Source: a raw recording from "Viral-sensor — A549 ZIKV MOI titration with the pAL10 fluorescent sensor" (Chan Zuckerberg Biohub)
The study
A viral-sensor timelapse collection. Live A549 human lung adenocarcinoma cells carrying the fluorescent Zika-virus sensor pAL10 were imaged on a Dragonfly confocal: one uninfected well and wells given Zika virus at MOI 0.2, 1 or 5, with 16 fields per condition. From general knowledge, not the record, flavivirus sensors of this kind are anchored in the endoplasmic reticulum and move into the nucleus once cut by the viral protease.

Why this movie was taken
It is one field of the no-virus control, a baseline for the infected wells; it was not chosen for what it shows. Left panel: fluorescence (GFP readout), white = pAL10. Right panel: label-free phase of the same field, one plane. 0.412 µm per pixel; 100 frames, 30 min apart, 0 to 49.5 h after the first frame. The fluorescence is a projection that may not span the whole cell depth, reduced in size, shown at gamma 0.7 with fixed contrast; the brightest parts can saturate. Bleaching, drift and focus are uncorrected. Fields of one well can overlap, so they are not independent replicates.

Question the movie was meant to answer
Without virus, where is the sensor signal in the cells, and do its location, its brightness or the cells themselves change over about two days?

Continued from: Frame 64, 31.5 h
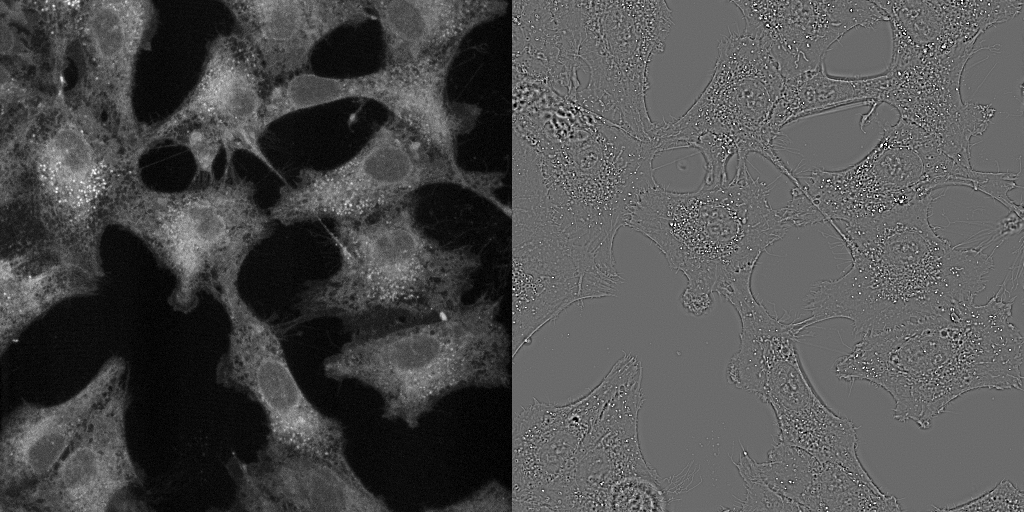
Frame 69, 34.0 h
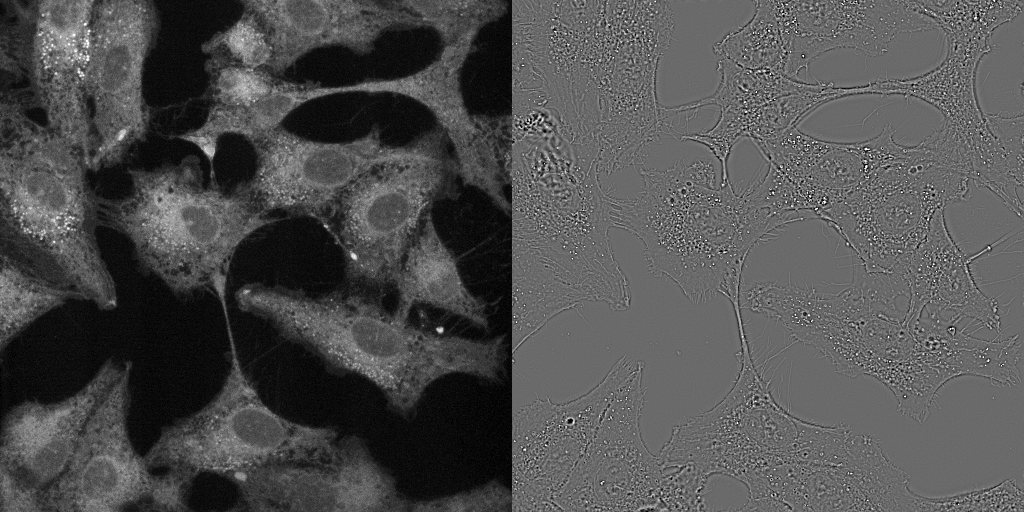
The inward-moving cell has most likely divided, the first clear division since the lower-left cell's at 15.5–16 h, while the sensor elsewhere stays ER-like. Its strand to the central cell parted between 32.0 and 32.5 h. The cell's nuclear outline then became indistinct, and by 33.0 h it was a thick, round body with radial fibres and a bright sensor zone around a dimmer centre, probably ER surrounding the spindle and chromosomes. Two compact bodies lay there by 33.5 h and were spreading by 34.0 h; their nuclei are not yet well resolved, so re-exclusion of the sensor remains to be seen. Its earlier drawing back may have been partly preparation for mitosis. Followed back along the right side, it appears to be a daughter of the right-hand cell's division at 6.5–7 h, giving a cycle of about 26.5 h.

A sensor-rich wedge stays anchored to the left-hand cell, probably a process left as the body rounded. The broken strand's far end contracted to a bright spot, then drew out into a rod and beads.

The lower cell pulled away from the left-hand cell, thinning their contact to a taut bridge. Resolved interphase nuclei remain rimmed and dimmer than dense ER.

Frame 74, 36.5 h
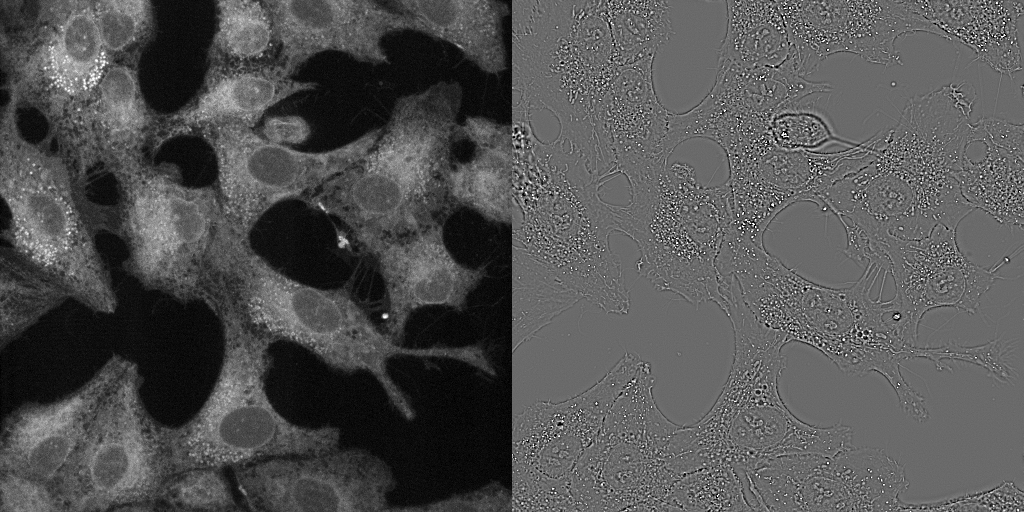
The cells are now in a small burst of division, and the sensor regains its ER-like pattern afterwards. The daughters that appeared at 33.5 h have flattened, and their nuclei are again rimmed and dimmer than dense ER, supporting division and re-exclusion. In the upper-left group, a cell whose nucleus was mottled at 34.5 h gave way to two compact bodies by 35.5 h, then two rimmed nuclei, probably another division.

The upper cell also lost its smooth nuclear outline at 35.0 h as its long right-hand arm failed. The arm's far end balled up into a granular mass still tethered to the cell, then flattened by 35.5 h with no nucleus resolved, so cytoplasm may have been left behind. The body was a small sphere with sensor around a dim centre at 35.5–36.0 h, then elongated by 36.5 h with fibres still anchored. Mitosis nearing anaphase is likely, but death is not excluded until daughters appear.

Below, the lower-right cell's ruffled front reached the left-hand cell by 35.5 h. The taut bridge there broadened as ER-filled cytoplasm spread into it, so a strained link can be reinforced rather than break.

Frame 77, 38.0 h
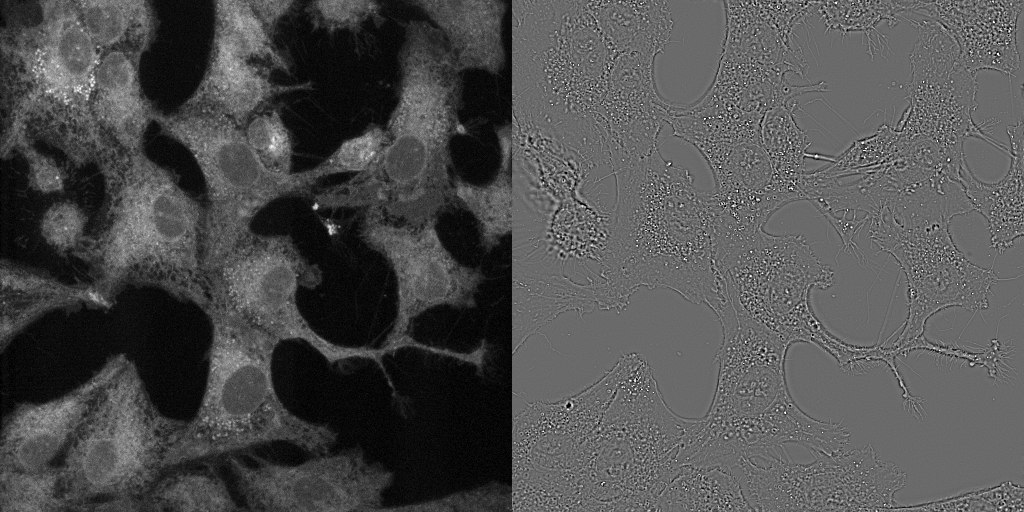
The division burst continues, and the first daughter nucleus to resolve again excludes the sensor. The upper cell split into two compact bodies by 37.0 h, settling the earlier doubt in favour of mitosis over death. Its daughters flattened by 38.0 h, and the phase-visible link between them is probably an intercellular bridge. The left daughter has a dim, rimmed nucleus beside a bright cluster, perhaps gathered vesicles or compact ER; the right one's nucleus is not yet clear.

The puncta-rich cell at the far left contracted abruptly between 37.0 and 37.5 h onto retraction fibres, its nuclear area mottled. By 38.0 h it was a thick hourglass, most likely cytokinesis. Its reduced, patchy signal may reflect its lobes rising above the imaged depth rather than sensor loss.

The lower-right cell instead drew its body inward while its anchored arms thinned into a branched tether, now linked to the right-hand neighbour. Its intact nucleus fits migration or retraction. A cell at the top edge contracted at 37.5 h onto retraction fibres with sensor around a dark, irregular centre, probably also in mitosis.

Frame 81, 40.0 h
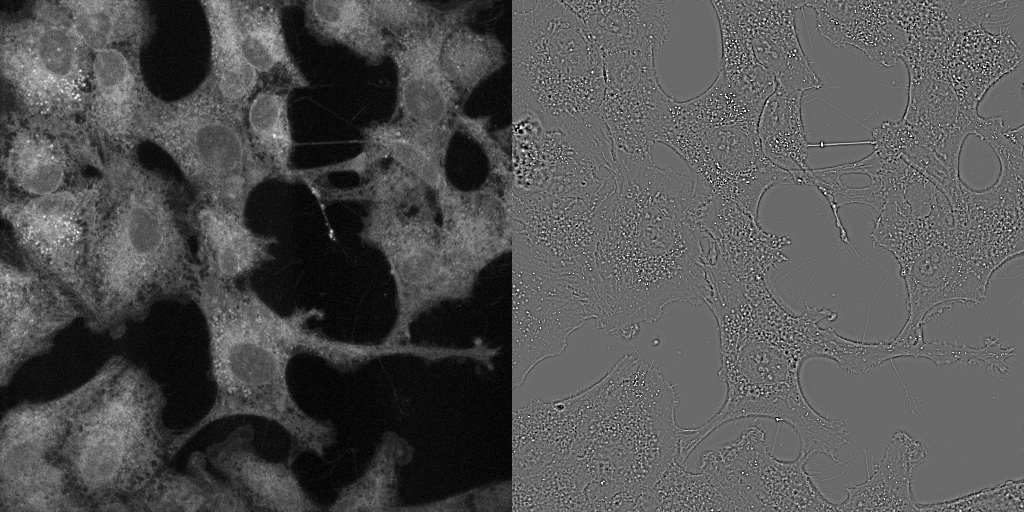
The division burst continues, and wherever a daughter nucleus can be resolved, the sensor is again excluded. The hourglass cell at the far left became two bodies by 38.5 h and showed rimmed nuclei by 39.0 h, confirming cytokinesis. Its signal rebounded as the daughters flattened, supporting imaging depth rather than sensor loss, and its puncta cluster beside the lower daughter's nucleus.

The lower-right cell rounded by 39.0 h, with sensor around an irregular dark centre, probably its condensed chromosomes and spindle. By 39.5 h two bodies lay there; the upper now has a small rimmed nucleus, while the lower seems to overlie its neighbour. The earlier drawing-in therefore probably led into mitosis. The anchored arm persisted and re-thickened, perhaps guiding re-spreading.

A top-right cell likewise rounded at 38.5 h and had split by 39.0 h. A flat cell at the lower edge withdrew onto retraction fibres by 39.0 h, and two cells crawled back into view there by 40.0 h, probably its daughters. The upper cell's daughters now both have rimmed nuclei but remain joined by a lengthening bridge with a central bead, probably the midbody, so abscission may be incomplete.

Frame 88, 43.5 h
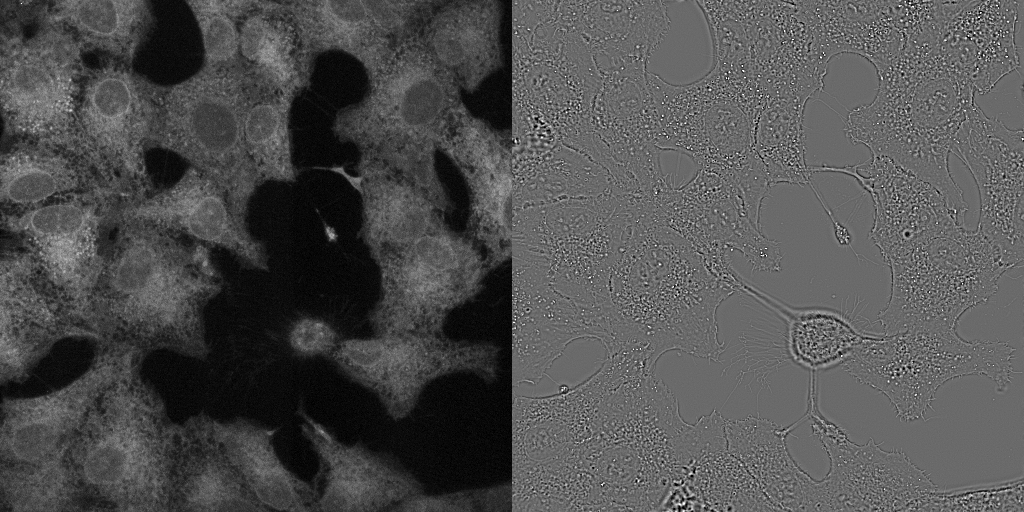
The lower-right cell's division now resolves fully, and the neighbour its second daughter had overlain has itself rounded up, probably entering mitosis. That daughter showed a small rimmed nucleus beside the neighbour's larger one by 41.0 h, then slid out and spread along the old anchored arm by 43.0 h, supporting its role as a guide. The neighbour thinned its lower process to a strand by 43.0 h as its nucleus became smaller and less distinct. By 43.5 h it was a sphere held by tethers and retraction fibres, with sensor around a mottled, dim interior. Death is not excluded until daughters appear. Tracked back, it and the lower-right cell are sisters from the vacuolated cell's division near 9.5 h, so their cycles differ by about 4.5 h.

The upper cell's daughters lost their beaded bridge between 41.0 and 41.5 h, consistent with abscission, though tearing is possible as the right daughter crawled away. A sensor-rich knob travelled down the hanging strand and joined its tip by 43.5 h, probably membrane moving along a tether.

The field is dimmer at 43.5 h, perhaps from focus or bleaching; interphase nuclei still exclude the sensor.

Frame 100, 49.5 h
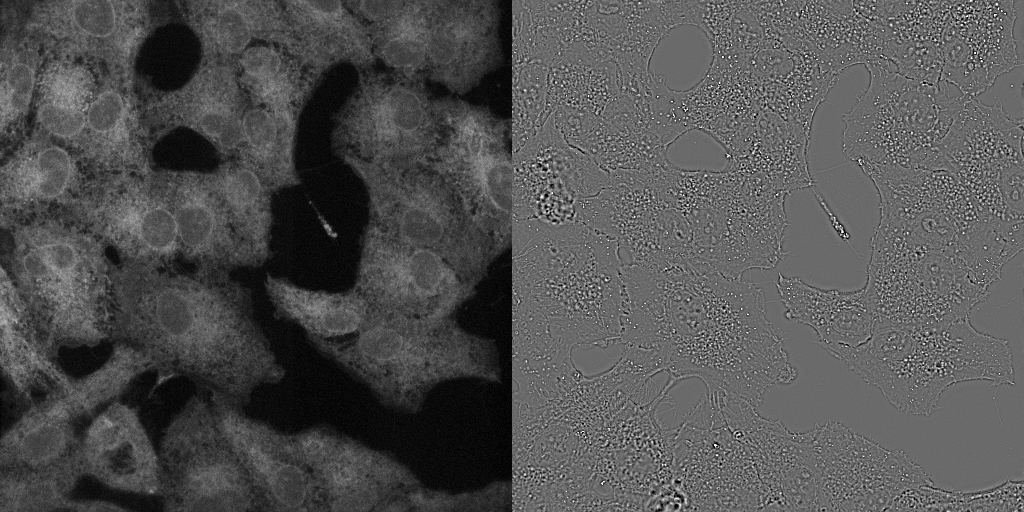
The division burst runs to the end, and the sensor again re-establishes its ER-like pattern. The sphere seen at 43.5 h was mitotic: by 44.5 h its two daughters lay along the old upper-left and right arms, so the tethers probably guided re-spreading. Both soon showed rimmed nuclei. A thin strand between them, beaded at 46.5 h, was gone by 47.5 h, consistent with a midbody and abscission.

The puncta-rich upper-left cell held sensor around a dark centre at 44.5 h and was two cells by 45.0 h; by 46.0 h both had rimmed nuclei with puncta clustered beside them, so puncta are inherited. The cell with the large dim nucleus contracted at 46.5 h and was two bodies at 47.0 h. The central cell, now at the top right, lost its nuclear outline at 47.0 h and was two bodies at 47.5 h. A lower-left cell now holds sensor around an irregular dark centre, probably chromosomes and spindle. The far-left cell's double nuclear profile may be a deep fold or an overlap.

Over two days, sparse cells became a nearly continuous sheet. Mean sensor signal in cell-covered area fell about 40%, with similar or smaller falls in other control fields, perhaps bleaching or thinner cells. No resolved interphase nucleus showed lasting sensor accumulation.

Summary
A549 cells hold uncut pAL10 in an ER-like cytoplasmic mesh and nuclear rim, and they rebuild that pattern after each division that can be followed. Sparse, spread cells (0 h) pulled apart, and at least five divided between 5 and 10 h, with resolved daughters regaining rimmed nuclei. From 10.5 to 32 h division was rare: one lower-left cell very probably divided at 15.5–16 h, partly out of view. Meanwhile cells crawled, ruffled and swapped neighbours, drawing failing contacts into strands. They sealed a ring-shaped gap that shrank until about 26 h, then reopened and came apart by 29.5 h, so closure was reversible. From 33 h divisions resumed and continued to the end. Rounding cells held sensor around a dim centre, probably chromosomes and spindle, then split and flattened. By 49.5 h cells covered about 73% of the field, up from 26%, through division, spreading and some immigration. Adhesion, actin and organelle roles are inferred, since only the sensor was labelled.

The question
The movie answers location clearly and brightness only partly. Without virus, the sensor stays cytoplasmic and ER-like: rims and a mesh are visible at 0, 17.5, 25, 36.5 and 49.5 h. Interiors are not empty. In 18 nuclei sampled at 0, 36.5 and 48 h they had 0.6–1.0 times the median signal of the surrounding cytoplasm. In a field infected at MOI 5, bright nuclei at 29.5 h had at least 4–16 times that signal, many of them saturated, so real accumulation would be obvious. Squeezing blurred this contrast temporarily (17.5, 23 h), and mitosis disrupted it until daughters flattened (33–36.5 h). Mean signal in cell-covered area fell about 40% by 49.5 h, and 28–40% in two other control fields, so this is not peculiar to one field; bleaching, flatter cells or lower sensor content cannot be separated. The cells changed greatly, dividing and filling the field, with no confirmed death. One field cannot give a false-positive rate.

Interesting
1. Sensor-bright puncta gathered beside some nuclei, strongly in upper-left cells at 36.5 h, and both daughters inherited them at 45–46 h. In the infected field, cells with sensor-filled nuclei still hold cytoplasmic puncta, suggesting that some are not releasable ER sensor. They could be retrieved membrane in lysosomes, or autofluorescence. Test with sensor-free cells, LysoTracker, an ER marker and blocked lysosomal acidification.

2. Daughters re-spread along arms anchored before mitosis (40–44.5 h), suggesting that retained adhesions preserve the mother's shape and direction. In other cells retraction fibres do guide respreading into the mother's footprint (PMC7614879). Confidence is moderate, from few cells. Test by labelling integrins, cutting tethers with a laser and comparing daughter directions.

3. Most divisions fell into two periods, 5–10 h and from 33 h, and five cells could be followed by eye from birth to division: about 26.5, 30, 31.5, 35 and 37.5 h. The two waves therefore look like successive rounds of one partly synchronous population, spread out by variable cycles; sisters differed by about 5 h. These cycles exceed a 19 h doubling time reported for A549 (PMC6039982), perhaps from light, sensor load or culture conditions. Confidence is moderate: cells are few and some leave. Test by tracking lineages across all fields with a FUCCI cell-cycle reporter and with less light.

